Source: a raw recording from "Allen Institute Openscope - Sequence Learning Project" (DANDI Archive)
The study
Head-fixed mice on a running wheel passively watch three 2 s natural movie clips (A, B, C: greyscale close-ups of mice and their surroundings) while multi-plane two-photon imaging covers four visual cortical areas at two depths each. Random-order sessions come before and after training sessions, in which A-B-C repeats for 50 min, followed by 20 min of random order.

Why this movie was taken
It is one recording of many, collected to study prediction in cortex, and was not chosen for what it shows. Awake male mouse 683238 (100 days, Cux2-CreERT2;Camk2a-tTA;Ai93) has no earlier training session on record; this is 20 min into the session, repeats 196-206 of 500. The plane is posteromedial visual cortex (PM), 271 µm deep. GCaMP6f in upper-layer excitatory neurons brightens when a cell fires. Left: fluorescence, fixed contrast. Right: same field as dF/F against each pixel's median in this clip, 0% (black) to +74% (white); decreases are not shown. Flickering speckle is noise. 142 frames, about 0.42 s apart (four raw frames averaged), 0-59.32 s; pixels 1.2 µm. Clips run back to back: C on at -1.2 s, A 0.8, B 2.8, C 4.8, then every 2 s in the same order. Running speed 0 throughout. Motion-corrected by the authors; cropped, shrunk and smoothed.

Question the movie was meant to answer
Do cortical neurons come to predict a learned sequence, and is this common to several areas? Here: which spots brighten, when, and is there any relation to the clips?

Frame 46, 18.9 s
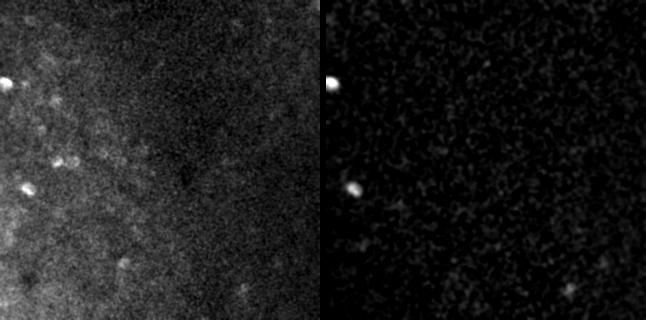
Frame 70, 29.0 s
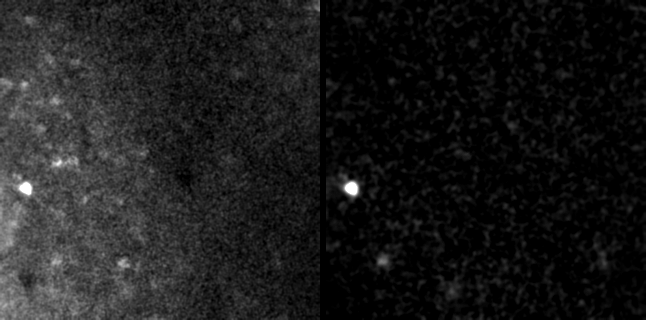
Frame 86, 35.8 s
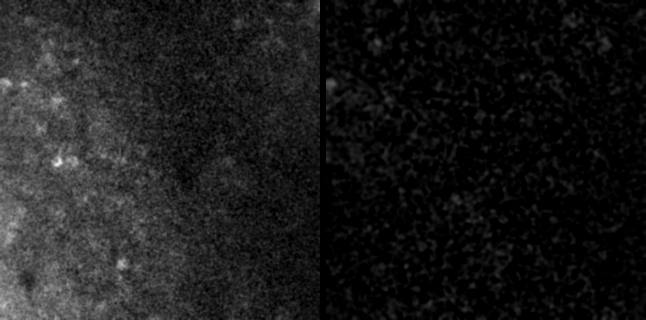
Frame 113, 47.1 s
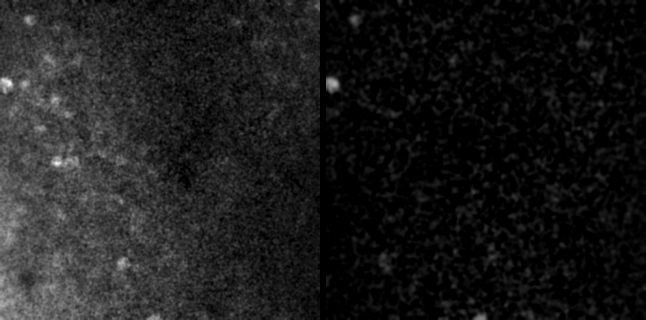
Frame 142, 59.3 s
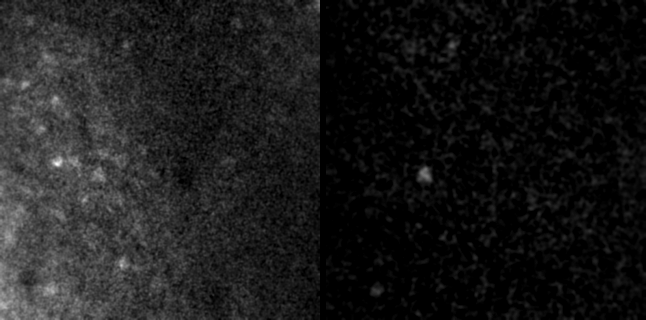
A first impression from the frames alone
An early-B neuron may respond strongly on every second pass of the sequence. Sorted by cycle, the upper-left cell is clearly active in B at 9.7, 21.5-21.9, 33.2-33.7, 45.4 and 57.2 s, all alternate cycles (B onsets 8.8, 20.8, 32.8, 44.8 and 56.8 s). In the cycles between, the notes report clear firing only at 27.3 s, a weak response at 39.5 s and barely any near 51 s, and none is noted in the B clips starting at 2.8 or 14.8 s. The notes treated this as variable strength. The ordering suggests a 12 s alternation, although the stimulus period is 6 s. A strong response could depress its inputs or raise adaptation for longer than one cycle, or local recurrent circuitry could period-double under periodic drive. This was found after looking at many cells, and 27.3 s is an exception, so chance is a serious alternative.

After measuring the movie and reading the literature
Cell's strong-weak alternation not established as a rhythm
For one minute a neuron in a mouse's visual cortex answered the same film clip more strongly on most alternate showings, but the same neuron did not clearly alternate the next day and few other cells did, so ordinary variability falling into a suggestive order is more likely than an every-other-time rule.

The test that would settle this, strength over all 500 repeats, cannot be run here, and the one replicate available did not show the effect.

A neuron near the top left of this PM plane answers early clip B with very unequal strength. The reader saw strong passes on alternate cycles and proposed a 12 s rhythm under a 6 s stimulus, through depression or period doubling.

The order is in the pixels. Ten early-B peaks are 21, 55, 11, 78, 55, 48, 19, 72, 15 and 62% dF/F; even cycles exceed odd ones (63 against 24%, exact p = 0.024; integrals 0.008). Cycle 5 is a full exception, and large events at the start of A, 85% at 7.1 s and 43% at 37.0 s, were left out. xy motion, sampling phase, averaging and neuropil subtraction do not explain it. Excerpting ten of 500 repeats and choosing a cell afterwards could.

The same cell was re-found next day under the same order. It still prefers early B, but 58, 37, 60, 12, 55, 35, 10, 17, 18 does not alternate significantly (detrended p = 0.31, lag-1 -0.04), with 86% power for the main-movie effect. A hint remains: detrended lag-1 -0.64, p = 0.066, but -0.43, p = 0.22 on integrals. Across four fixed-order movies 3 of 24 clip-locked cells alternate at p<0.05, and mean lag-1 is +0.06.

In the main clip the variation is not private. Background far from the cell follows its B strength (r = 0.86), 92% of the field is about 1% brighter on even B cycles, and regressing background out leaves little alternation (lag-1 -0.13). A second of three early-B cells has the same parity; the third does not. But this link is not general: it is positive at p<0.05 in 3 of 24 locked cells, -0.30 for this cell next day, and near zero for its A and C windows. I therefore claim it for B in this clip only. Its cause, arousal, movement or focus, is untested; image sharpness also covaries (r 0.83).

Specific depression meets an exception: the 85% event was followed 2 s later by a strong B. Network period doubling is not excluded, but background alternated only around B onset and not next day.

The nearest paper opened, PMC8397750, describes brief, time-fixed responses of variable gain to repeated natural movies in mouse V1. What is left as new is the order of strengths in one cell over ten cycles, which is not established. I conclude ordinary variability in a suggestive order, about 80% likely.

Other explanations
1. Network period doubling or a passing 12 s fluctuation in step with the sequence: about 8%. For: background and 2 of 3 early-B cells share the parity. Against: 1 of 3 does not; background alternates only at phases 1.5 and 2.0 s of 12 tested (p 0.008, 0.024; others >=0.14); 12 s is not a leading background period; next day background p 0.57.
2. Cell- or synapse-specific depression lasting over 6 s: about 5%. For: negative lag-1; detrended hint next day (p 0.066). Against: the largest event (85%, 7.1 s) was followed 2 s later by a strong B (55%), and 78% was followed by 55% then 48%; little alternation is left after regressing out background. Not excluded: the 43% event at 37.0 s preceded a weak B (19%).
3. Focus or movement change: about 5%. For: sharpness covaries (r 0.83, alternation p 0.032), one static spot varies about 10% (p 0.063; another p 0.60); axial motion unmeasured. Against: a few percent sharpness change does not turn 11% into 78%; xy shift <=0.1 px; transients decay over several frames.
The remaining 2% is for causes not considered. Chance order with or without a shared gain is counted in the best explanation.

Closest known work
Nearest opened: PMC8397750 (passages; Xia et al. 2021). Mouse V1 cells answer a repeated natural movie with brief, time-fixed episodes whose strength varies between trials and weeks. Same: fixed latency after clip onset, variable gain, within and across days. Differs: V1, not PM; no strong-weak ordering in the passages read. Left as new: only the suggestive order in one cell and ten cycles, which is not established.
PMC5597595 (opened at passages): barrel cortex cells adapt or facilitate to 2-32 Hz trains, little adaptation at 2 Hz; anaesthetised, far faster; no alternation in the passages read.
PMC4534383 (search abstract only): shared multiplicative and additive factors in visual cortical variability. Same: shared gain; differs: spikes, no periodic order.
PMC5187367 (abstract only): subharmonics in human flicker potentials; EEG, far faster drive.
PMC10849505 (abstract only): sequence learning in mouse V1 layer 2/3 by two-photon; opening mentions no alternation.

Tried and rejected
Frame-sampling alias: lag of first frame after onset does not follow parity. Four-frame averaging can blunt peaks, but 2 s integrals alternate as well. xy motion, duplicated frames. Display median baseline is one value per pixel and cannot alternate; raw left panel used. Neuropil contamination. Alternation of the mean of other cells (z p 0.87). Pre-B background predicting B strength (r 0.09). Background link as a general rule: 3 of 24 cells. Random-order test: 8 B responses 5, 73, 27, 3, 10, 4, 23, 3 at irregular gaps, too few. Excerpting 10 of 500 repeats, and choosing the cell after looking, could have produced the apparent rhythm.

